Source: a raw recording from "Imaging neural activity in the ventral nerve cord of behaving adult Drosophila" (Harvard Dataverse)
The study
The authors open the dorsal thorax of tethered adult flies to image nerve cord neurons by two-photon microscopy during behaviour on a spherical treadmill. MANs project from the nerve cord to the brain; earlier activation experiments implicated them in backward walking, but their natural activity was unknown.

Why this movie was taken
It is one of many trials collected to see what MANs encode; it was not chosen for its content. Left: x-z cross-section of the neck connective (0.104 µm/px horizontally, vertical is depth, scale unknown) in a MAN > GCaMP6s, tdTomato female. Cyan is GCaMP6s (calcium), red is activity-independent tdTomato, white is both. The line labels a dorsal and a ventral pair, but spots are not individually identified. Frames average two scans, without added motion correction; changes shared by both colours suggest tissue motion. Right: infrared side view, one snapshot per frame, so steps and walking direction are unresolved; yellow tint marks movement; black means no video (available 0.8-245.4 s). 300 frames, 0.821 s apart. Air puffs: 27.0, 28.4, 44.2, 49.8, 69.2, 100.7, 104.1, 109.9, 111.5, 113.2, 114.9, 116.9, 149.2, 151.1, 153.1, 191.9, 193.8, 198.7, 231.8, 235.9, 238.7 s.

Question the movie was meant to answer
Does calcium in these axons change during the trial, in which spots, and how does any change relate to the fly's movements and the puffs?

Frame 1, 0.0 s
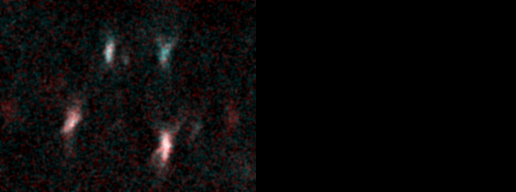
The moonwalker ascending neurons run from the ventral nerve cord, which houses the leg circuits, up through the neck connective to the brain, so they are placed to report body movement or state to brain circuits. This cross-section cuts their axons roughly end-on. When an axon fires, calcium enters through voltage-gated channels and GCaMP6s brightens, then fades over roughly a second or more, so at this frame rate the movie can show bouts of activity but not spikes. tdTomato fills the same axons regardless of activity. A real calcium rise should therefore lift GCaMP6s alone, while tissue shifting as the fly moves should change both. The air puffs will test whether the axons follow the stimulus, the movement it provokes, or neither.

Four main axonal profiles stand out, probably the dorsal pair above and the ventral pair below. The upper two carry relatively more GCaMP6s, especially one of them, and the lower two relatively more tdTomato. Such differences could come from reporter expression, depth or resting calcium, so one frame cannot say which axons are active. The first puff is 27 s away and there is no behaviour video yet, so this serves only as a starting reference, not a proven resting state.

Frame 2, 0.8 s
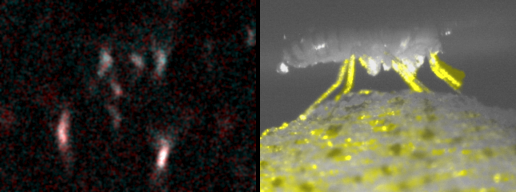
The fly is already moving 26 s before the first puff, so this activity is self-generated. Movement tint covers the legs and much of the ball surface, which fits legs pushing the treadmill, probably walking, though one snapshot cannot give direction or gait.

The neck connective moves with the body. All four main axonal profiles shift together, deeper and slightly sideways, by unequal amounts, so the tissue is probably deforming as well as sliding. Smaller profiles now appear between the dorsal pair and below it, carrying both reporters. They are most likely neurites brought into the optical section, not axons that have just become active.

No axon shows a clear calcium rise. The dorsal pair looks whiter, with GCaMP6s less dominant over tdTomato than before, and the ventral pair still carries relatively more tdTomato. With this much displacement, that modest dorsal change may be sampling. Movement therefore comes here without an obvious MAN response, but the fly's state at 0 s is unknown, so activity that began earlier cannot be excluded.

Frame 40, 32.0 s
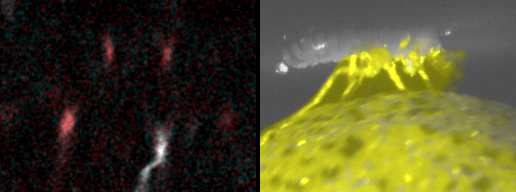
The dorsal MAN pair probably began the trial with raised calcium that then fell. GCaMP6s fades in both axons over roughly the first 8 to 10 s while tdTomato persists, so they are tdTomato-dominated by 11.5 s and remain so to 32.0 s. This makes me revise the earlier reading: the dorsal change at 0.8 s was probably the start of a real decline, not just sampling.

The ventral axons do not behave as a pair. The deeper one carries a mixed signal during walking, then gains calcium while the fly stands still: it is GCaMP6s-rich as the fly halts at 22.2 s, dips at 24.6 s and is strongest at 25.4 to 26.3 s, then stays high as walking resumes to 32.0 s. Its partner rises only briefly at the halt and is tdTomato-dominated from 26.3 s. A one-sided rise argues against global bleaching or a shared shift.

The fly walks vigorously from 4 to 21 s, stands from 22 to 25 s and moves again from about 27 s, with no renewed dorsal rise. The deeper ventral rise starts before both the 27.0 s puff and the new walking, so neither caused it. It may report posture or a state that precedes movement.

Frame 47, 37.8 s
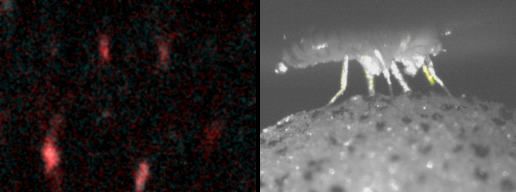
The deeper ventral MAN axon loses calcium as the fly stops walking. While the legs and ball move vigorously, through 35.3 s, this axon stays GCaMP6s-rich. By 36.1 s the ball is almost still, yet GCaMP6s remains strong alongside bright tdTomato; it weakens at 36.9 s and leaves a tdTomato-dominated axon at 37.8 s. The lag suits calcium clearance and slow GCaMP6s decay after firing drops. Because tdTomato stays bright as GCaMP6s falls at 36.9 s, displacement alone is a poor explanation, though the axon then shifts deeper and is partly cut off at the field edge.

The last puff was at 28.4 s, so the halt and decline are not time-locked to one. Stopping cannot be a simple off-switch for this axon, because the previous halt, at 22.2 s, came with a rise that lasted through standing. The two halts leave the legs in different places, one hind leg stretched far back in the first, so the axon could report posture or turning rather than walking itself. The dorsal pair and the other ventral axon stay tdTomato-dominated, so the signal remains one-sided. Small neurites between them come and go in both reporters, probably sampling.

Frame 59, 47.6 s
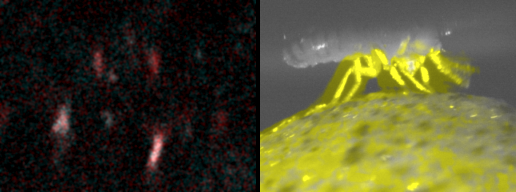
The ventral MAN axons gain calcium as the fly resumes vigorous movement, the shallower one first. While the fly stands nearly still through 42.7 s, all four main axons are mostly tdTomato-dominated, which extends the low state seen after the last stop. The legs start to move in the frame at 43.5 s, too close to the 44.2 s puff to say which came first, and at 44.3 s the ventral axons show no GCaMP6s rise although legs and ball are moving. The deeper axon gains a little GCaMP6s at 45.1 to 46.0 s but is tdTomato-dominated again at 46.8 s. That is when its shallower partner switches, in a compact profile with bright tdTomato, which supports a real rise. By 47.6 s the partner stays high and the deeper axon follows.

The split profiles at 44.3 and 45.1 s fit tissue movement between averaged scans. The response is no longer one-sided, and the order of the two ventral axons reverses the earlier preference for the deeper one. A delay of two to three seconds suits sustained movement, a turn or arousal better than a brief puff response, though the puff may have triggered both. The dorsal pair stays tdTomato-dominated, so movement alone does not raise its calcium here.

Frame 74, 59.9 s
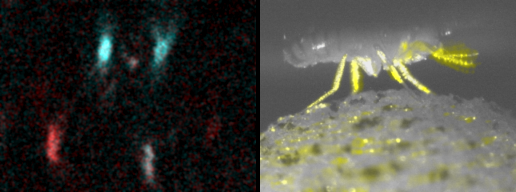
The dorsal MAN axons switch on together, the clearest activity event so far. Both are tdTomato-dominated through 51.7 s, turn GCaMP6s-rich at 53.3 s and reach their highest share at 59.1 to 59.9 s. Displacement splits their profiles at 54.2, 57.5 and 59.1 s, but cannot easily explain two axons reversing their reporter ratio together while the shallower ventral axon falls. GCaMP6s decay alone should not sustain this for several seconds, so firing probably continues, perhaps through shared input.

The deeper ventral axon rises earlier: it is strongly GCaMP6s-rich by 51.7 s, after the 49.8 s puff, then fluctuates and is weaker by 59.9 s. Its partner loses its brief rise, so the ventral response is unequal again.

The fly moves through this episode, but not uniformly. Movement eases at 52.5 to 53.3 s as the dorsal pair comes on, and at 58.3 s the legs are drawn together under the body just before the peak. A particular leg action, such as bracing or pushing, may therefore matter more than walking. At 59.9 s the ball has nearly stopped while the forelegs, held forward, keep moving; calcium this soon after the stop may simply linger. The onset comes about 3.5 s after the puff, so a direct puff response is unlikely, although the puff could have started a slower change.

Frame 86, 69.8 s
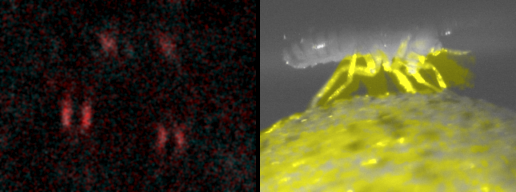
The dorsal MAN axons switch off together, ending their shared calcium episode. Their GCaMP6s share falls steadily from 60.7 s, is about even with tdTomato at 63.2 s and leaves both tdTomato-dominated from 64.0 s. The fall has a time constant of roughly 2 s and shows no second rise, as expected if firing ended around the time the ball stopped and calcium and GCaMP6s then relaxed. Displacement splits the profiles at 63.2 s, but the reversed ratio persists afterwards. The deeper ventral axon declines earlier, losing its GCaMP6s between 59.9 and 63.2 s, while its partner stays low.

The ball is almost still from 60.7 s, whereas the forelegs, held forward, sweep the air to about 64 s and then move only a little. The dorsal fall begins while they are still sweeping and is not slowed by it, so this foreleg movement does not sustain dorsal firing. The overlap of foreleg action with high dorsal calcium is more likely clearance left over from the preceding episode.

At 69.8 s, 0.6 s after the puff, the fly moves vigorously, yet all four axons remain tdTomato-dominated. Neither puff nor movement onset evokes an immediate rise, though a delayed one remains possible.

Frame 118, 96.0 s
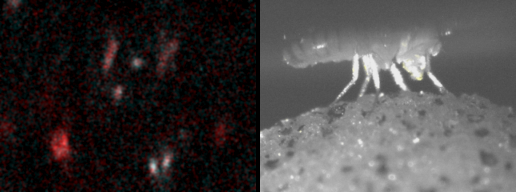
The dorsal MAN axons switch on together twice. One begins to rise at 70.6 s and both are GCaMP6s-rich by 72.2 s, two to three seconds after the 69.2 s puff and the start of movement. They stay high to about 85 s, well beyond decay from one burst, so firing probably continues. Both then fade and are tdTomato-dominated from 87.8 to 90.3 s. At 91.1 s both turn GCaMP6s-rich again, peak near 92.7 s, and fade from 94.4 s as the fly stops. With the last puff 22 s earlier, this second rise is probably internally driven.

The ball moves throughout both episodes and also through the gap between them, so walking alone does not set dorsal activity. At 70.6 s the hind legs are bowed and the forelegs planted ahead, an apparently braced posture, but no single posture marks the second rise. A particular movement, walking direction or arousal could each contribute; walking direction remains unknown.

The deeper ventral axon also gains calcium, GCaMP6s-rich by 73.9 s, but fluctuates separately, stays high through the dorsal gap and keeps GCaMP6s after the halt. Its partner stays tdTomato-dominated. The axons stretch, split and shift as tissue moves, but one shared displacement cannot explain these different reporter ratios.

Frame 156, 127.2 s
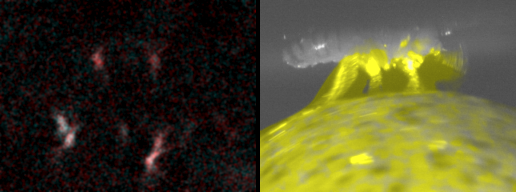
The dorsal MAN axons switch on together again, during vigorous walking. They stay tdTomato-dominated from 96.0 through 119.0 s, despite seven puffs and several bursts of leg movement, then are both GCaMP6s-rich at 119.8 s, 2.9 s after the last puff. Their GCaMP6s share falls from 122.3 s and they are tdTomato-dominated by 125.6 s, although legs and ball still move fast. This looks like one short burst of firing followed by clearance. Puffs alone therefore do not reliably drive this pair, and neither does sustained walking; a transient, such as a change of locomotor state or one component of movement, fits better. Repeated puffs may have built up the arousal behind this bout.

The ventral axons change out of step. The deeper one stays GCaMP6s-rich while the fly stands at 96.0 to 97.7 s. Its partner rises abruptly at 104.2 s, about when the 104.1 s puff arrives and just after the fly starts to move, and stays raised to 106.7 s as the deeper one falls. It rises again around the 109.9 s puff. The deeper axon is high at 114.1 s and 118.2 to 119.0 s; the two are similar near 123 to 126 s, and the partner leads at 127.2 s. Since some highs occur while the fly stands, I would not tie ventral calcium to walking; lateralised posture, intended turning or a puff-linked input to the shallower axon are possible. Both ventral profiles stretch at 122.3 s through tissue motion.

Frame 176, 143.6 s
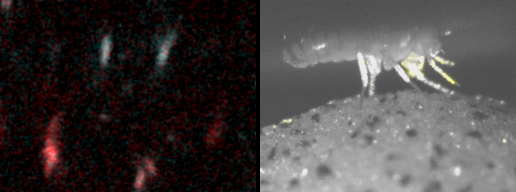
The dorsal MAN axons switch on together again, now without a recent puff: the last was 20 s before their rise. They stay tdTomato-dominated through vigorous walking to 134.6 s, the momentary halt at 135.4 s and the restart at 136.2 s. At 137.1 s both begin to gain GCaMP6s as the hind legs are drawn forward under the body, and by 137.9 s they are strongly GCaMP6s-rich. They remain so to 142.0 s and weaken at 142.8 to 143.6 s, after the ball stops, when calcium is probably clearing. The profiles split at 137.9 s, but displacement cannot explain the paired ratio reversal.

This episode therefore probably arises internally, and neither sustained walking nor the restart itself is sufficient. The gathered legs resemble those just before the 59.9 s peak, so a whole-leg action such as bracing or pushing is a better candidate than the forelegs alone. Other rises, such as that at 91.1 s, lacked this posture, and snapshots cannot show the action itself.

The deeper ventral axon joins, strongest at 138.7 to 140.3 s, then much reduced at 143.6 s. Its partner stays at a lower, intermediate level and fades at the end, so the two do not trade places here.

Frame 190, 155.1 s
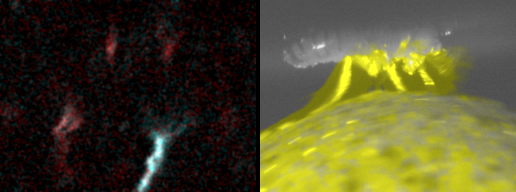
The deeper ventral MAN axon gains calcium strongly and alone as the fly is driven into vigorous movement. It is tdTomato-dominated while the fly stands and still so at 151.0 s, although the legs have been moving since just after the 149.2 s puff. It is GCaMP6s-rich at 153.5 s and more so at 155.1 s, when legs and ball move fast. Tissue motion stretches its profile but cannot explain the reversed reporter ratio. Repeated puffs, building arousal or locomotor drive could all cause the rise. This partly restores the ventral link to vigorous movement that I weakened earlier, though for this axon only: its partner whitens briefly at 151.0 s, then fades.

The dorsal axons finish clearing calcium, unequally at 145.3 s and fully by 147.7 s, while the forelegs stay lifted but still. Static foreleg posture therefore does not sustain their activity; a movement or its command might. They stay tdTomato-dominated through three puffs and the renewed walking, so dorsal and ventral axons probably carry different signals.

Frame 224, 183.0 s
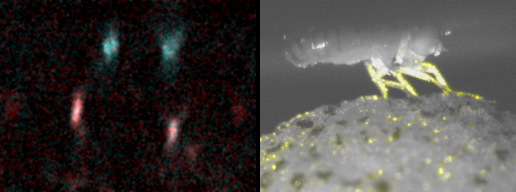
The dorsal MAN axons go through three rises, each shared by both axons. The first starts at 159.2 s, 6.1 s after the last puff, and is strong by 160.0 s, when the ball slows and the legs are drawn in under the body. It fades to a mixed signal by 167.4 s. The pair recovers to GCaMP6s-rich at 169.1 s, just after another slow, bent-legged moment at 168.2 s, then declines gradually and is tdTomato-dominated by 179.7 to 181.4 s. The third rise begins at 182.2 s and is strong at 183.0 s, as the fly pauses with its hind legs again pulled far forward under the body. This is a new onset within about 1.6 s, not a signal held over from earlier.

The fly walks vigorously through the rises and the falls between them, so walking does not set dorsal activity. Three rises beside a gathered or bent-legged posture, with the ball slowing, suit a brief bracing or pushing action, or the state that produces it; the first could still be a slow effect of the puffs, but the third comes about 29 s after one.

The deeper ventral axon stays GCaMP6s-rich to about 165 s, is tdTomato-dominated at 169.1 and 174.0 s despite fast walking, regains GCaMP6s at 178.1 to 182.2 s, then drops. My restored link to vigorous movement was therefore too strong. Its partner is raised around 160 and again at 168 to 171 s, again out of step.

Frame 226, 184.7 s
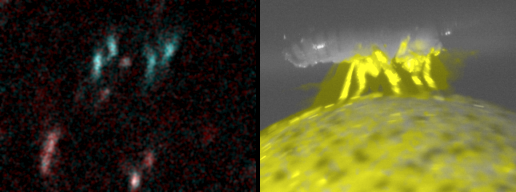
The dorsal MAN axons stay active as the fly goes from a brief pause back to fast movement, with no puff for about 30 s. Both are GCaMP6s-rich at 183.0 s, when the ball has slowed and the hind legs are held forward under the body. They remain so at 183.8 s, as the legs unfold and begin to move, and at 184.7 s, as legs and ball move fast. The pause interrupts a walking bout that was under way a second earlier, and the dorsal rise began as the legs gathered at 182.2 s. It therefore cannot be read as preparation for self-started walking; a bracing or pushing action, or the change of locomotor state around the pause, fits as well. Earlier restarts after puffs lacked an immediate dorsal rise, so restarting alone is not enough.

The ventral axons stay mostly tdTomato-dominated, so this restart does not recruit them promptly. Only part of the deeper one gains GCaMP6s at 184.7 s, too little to call a rise. Tissue motion between averaged scans doubles several profiles with a similar offset, yet both copies of each dorsal axon stay GCaMP6s-rich, which supports a real calcium signal.

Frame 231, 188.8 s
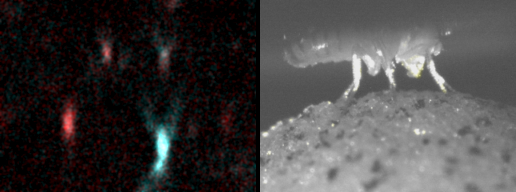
The deeper ventral MAN axon switches on as the fly stops, while the dorsal pair switches off. This axon shows a mixed reporter signal during fast walking at 185.5 s, gains GCaMP6s as the legs slow at 186.3 s, and keeps gaining after the ball is still at 187.1 s, becoming strongly GCaMP6s-rich by 188.8 s. A rise through standing suggests that firing continued after the halt. Tissue motion changes its depth and shape, but its partner stays tdTomato-dominated, so a shared shift cannot explain it. This resembles the rise during standing at 22 to 26 s and contrasts with the fall at 37.8 s, so halts differ for this axon.

The dorsal axons are GCaMP6s-rich until 186.3 s, then fade together, one to tdTomato dominance and the other to a weak mixed signal, as expected if firing fell around the halt and calcium cleared.

No puff has come since 153.1 s, so this exchange is internally driven. The ventral signal might report posture, a halting state or the slight movement still visible near the head; one episode cannot choose.

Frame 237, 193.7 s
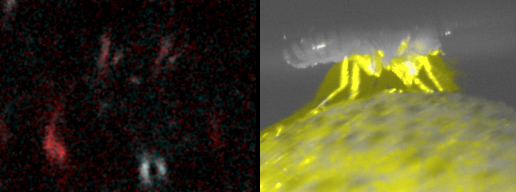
The deeper ventral MAN axon holds its calcium through standing and into the restart, and has only begun to lose it by the end. It stays strongly GCaMP6s-rich through 190.4 s while the legs and ball are still, and its GCaMP6s share is unchanged at 191.2 and 192.0 s, although tissue motion splits and dims the profile. It is only slightly lower at 192.9 s and 193.7 s, when legs and ball move fast and both displaced copies still carry clear GCaMP6s. Several seconds at this level while standing, longer than decay from a brief burst should allow, suggest that firing continued.

The legs begin to stir in the frame at 191.2 s and move strongly at 192.0 s, so movement and the 191.9 s puff are too close to order. Neither brings an immediate rise or fall in this axon. High calcium across the whole standing period fits posture or a halted state better than walking, although earlier highs during walking rule out a simple rule.

The dorsal pair largely completes its switch-off by 191.2 s and stays tdTomato-dominated through the restart, unlike at 183.8 s, so movement onset does not require its activity. The ventral partner stays low.

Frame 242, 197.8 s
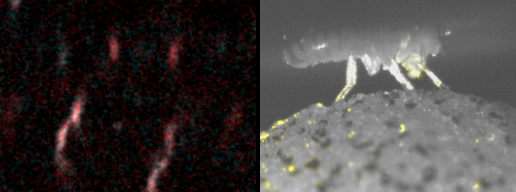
The shallower ventral MAN axon gains calcium briefly while its deeper partner loses it, so the two trade places again. The shallower one is tdTomato-dominated at 193.7 s, jumps to a mixed, clearly raised signal at 194.5 s and stays there to 196.2 s, where both displaced copies agree, which supports a real rise. It is falling again at 197.0 and 197.8 s. The deeper axon is clearly GCaMP6s-rich at 194.5 s, then loses that share steadily and is mostly tdTomato-dominated by 197.8 s, so most of its decline falls here, a few seconds after the fly left its standing posture.

The shallower axon's rise follows the 193.8 s puff within about 0.7 s, but it also falls within ongoing movement that slows, partly resumes at 195.3 s and stops by 197.8 s. The same axon also rose close to the 104.1 s and 149.2 s puffs, though not after every puff, so a stimulus-linked component is possible; opposed inputs tied to posture or turning remain possible too. This halt brings no rise in the deeper axon, so stopping alone does not recruit it. The dorsal pair stays tdTomato-dominated throughout.

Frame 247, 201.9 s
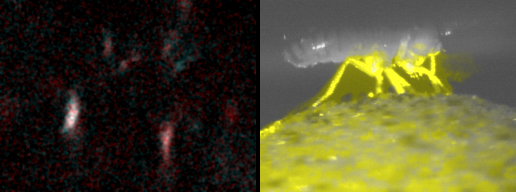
The shallower ventral MAN axon gains calcium alone among the ventral pair during a new bout of vigorous movement. It is tdTomato-dominated at 199.4 s, begins to gain GCaMP6s at 200.3 s, and is clearly raised at 201.1 and 201.9 s. At 201.1 s tissue motion splits both ventral profiles, yet both parts of this axon carry GCaMP6s while both parts of its partner stay tdTomato-dominated, so a real one-sided rise fits better than displacement.

The fly is already moving in the frame at 198.6 s, too close to the 198.7 s puff to say which came first. Calcium rises only after a second or more of movement, and is high as the ball's surface streaks at 201.9 s. Sustained drive or a turn therefore fits better than an immediate response to puff or onset, though a delayed puff effect remains possible. The partner was already low, so this shows asymmetry, not a fresh exchange.

The dorsal pair is tdTomato-dominated through 201.1 s. At 201.9 s both axons carry more GCaMP6s relative to tdTomato, probably the start of a shared rise, although tissue motion leaves them faint and smeared.

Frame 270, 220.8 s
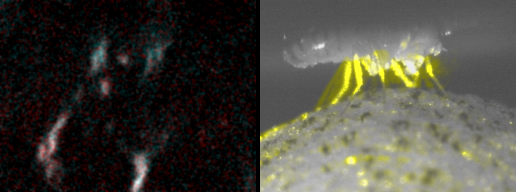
The dorsal MAN axons rise together in three waves, and the ventral axons join one after the other. The dorsal pair climbs from 201.9 s and is GCaMP6s-rich at 204.4 s, 5.7 s after the last puff, as the legs are drawn together under the body. It weakens by 207.6 s, rises again and is highest from 209.3 to 213.4 s, then weakens by 217.5 s. A third rise makes both axons GCaMP6s-rich at 218.3 to 219.9 s, still raised at 220.8 s. Repeated recovery long after the puff suggests renewed shared firing.

The highest wave accompanies an unusual posture, with the legs bent and gathered under the body and the ball slowed from 209.3 to 211.7 s, before fast ball movement at 212.6 s. This repeats the gathered posture seen beside several earlier rises, so a coordinated action of all the legs, such as pushing or bracing, may recruit the pair; it is less clear at the third wave, and strong arousal also fits.

The shallower ventral axon is strongly GCaMP6s-rich at 209.3 to 210.9 s, its highest of the trial so far, while its deeper partner is still tdTomato-dominated. The deeper one then rises, at 211.7 to 213.4 s, as the shallower one fades slightly. They overlap, so they are not strictly opposed, but they are staggered by about two seconds. This order suggests a leg or turning sequence rather than one common drive to all four axons.

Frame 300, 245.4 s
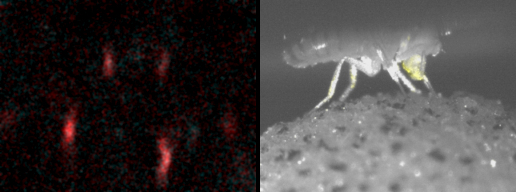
All four main MAN axons fall quiet as the fly stops, and one then fires alone. The dorsal pair is falling from its last rise, with a small recovery at 223.2 to 224.9 s. The deeper ventral axon is strongly GCaMP6s-rich from 221.6 to 224.1 s, far above its partner, while the ball turns and the extended forelegs move. The ball stops by 225.7 s, and by 228 to 230 s both dorsal axons and both ventral axons are tdTomato-dominated. tdTomato persists, so firing probably fell and calcium was cleared. The forelegs remain extended, again suggesting that static posture does not sustain dorsal activity.

The last three puffs each accompany a brief burst of movement but bring no dorsal rise. The deeper ventral axon stays low after the first two, then gains calcium alone around the third: it starts to rise in the frame at 238.0 s, too close to the 238.7 s puff to order, is strongly GCaMP6s-rich at 238.8 and 239.6 s, and fades to tdTomato dominance by 242 to 243 s while the fly stands. Its partner and the dorsal pair do not change, so tissue motion is a poor explanation.

Across the trial, shared dorsal episodes and unequal ventral activity suggest different signals. Dorsal calcium looks linked to particular whole-leg actions or states more than to puffs, whereas the ventral axons vary with posture, movement and some puffs without a simple rule; walking direction remains untested.

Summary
Moonwalker ascending neurons carry signals from the nerve cord to the brain. GCaMP6s reports their axonal calcium, and activity-independent tdTomato helps separate calcium changes from tissue motion. The two dorsal axons rose and fell together (correlation of their reporter ratios 0.96). They began raised, were quiet by 11.5 s, then rose again from 53.3, 70.6, 91.1, 119.8, 137.1, 159.2 (with a recovery at 169.1), 182.2, 201.9 (strongest at 209.3-213.4) and 218.3 s. Between most of these they returned to tdTomato dominance, for example at 87.8-90.3 and 179.7-181.4 s. When the fly halted, the signal fell with a time constant of about 2 s, so longer episodes imply continued firing, perhaps from shared input.

The ventral axons were less coordinated. The deeper one often changed alone, sometimes while the fly stood (25.4-26.3, 187.1-191.2, 239.6-240.5 s) and sometimes in fast movement (154.3-163.3 s). Its shallower partner rose alone at 104.2-106.7 and 201.1-203.5 s, and led it by about 2 s at 209.3-212.6 s. By 245.4 s all four axons were tdTomato-dominated while the fly stood, so most calcium had probably cleared without loss of the axons from view.

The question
The movie answers partly. Calcium clearly changes, jointly in the dorsal pair and unequally in the ventral axons.

Movement alone does not predict the dorsal signal. The pair is GCaMP6s-rich in about 44% of frames with a moving ball, and in 18% of frames with a still one, where the calcium is mostly decaying. It is low through long vigorous walks (11.5-21, 28-35, 128-134 s). Several of its clearest rises or peaks (58.3-59.9, 137.1, 160.0, 182.2-183.0, 204.4, 209.3-211.7 s) came with the legs drawn in under the body, often as the ball slowed, but others did not.

Puffs are neither sufficient nor needed for the dorsal pair: over all 21 there was no average dorsal change in the next 2.5 s, seven between 100.7 and 116.9 s brought no rise until 119.8 s, and rises at 91.1, 137.1 and 182.2 s came 20 s or more after one. The shallower ventral axon did rise on average soon after puffs, clearly after 104.1, 149.2 and 193.8 s, but not after all of them, and puffs also made the fly move. Walking direction and spot identity remain unresolved.

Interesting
1. The dorsal axons seem to act as a unit, which could reflect common input or electrical coupling. I am confident of the synchrony at this frame rate, and the two uppermost spots also rose together in puff-free trials of two other flies (correlations 0.97 and 0.95), but not of its cause. Faster motion-corrected imaging, paired recordings and innexin knockdown in these neurons could test it.

2. Dorsal calcium may report a whole-leg action such as bracing or pushing against the ball. A later survey of ascending neurons found that MANs encode pushing and backward walking, and forward walking more weakly [PMC10076225]. The gathered legs fit that, but one snapshot per frame cannot show a push, and some rises lacked the posture, so my confidence is moderate at best. High-speed leg tracking, ball-force measurement and brief silencing could separate action from arousal.

3. The ventral axons sometimes traded activity (104.2-107.5, 194.5-197.8 s) or followed one another (209.3-212.6 s), suggesting lateralised posture or turning signals. The inequality is fairly certain, but the meaning is a guess, since both also rose together. Aligning each axon's motion-corrected ratio to ball rotation, and to imposed left or right leg movements, would test it.

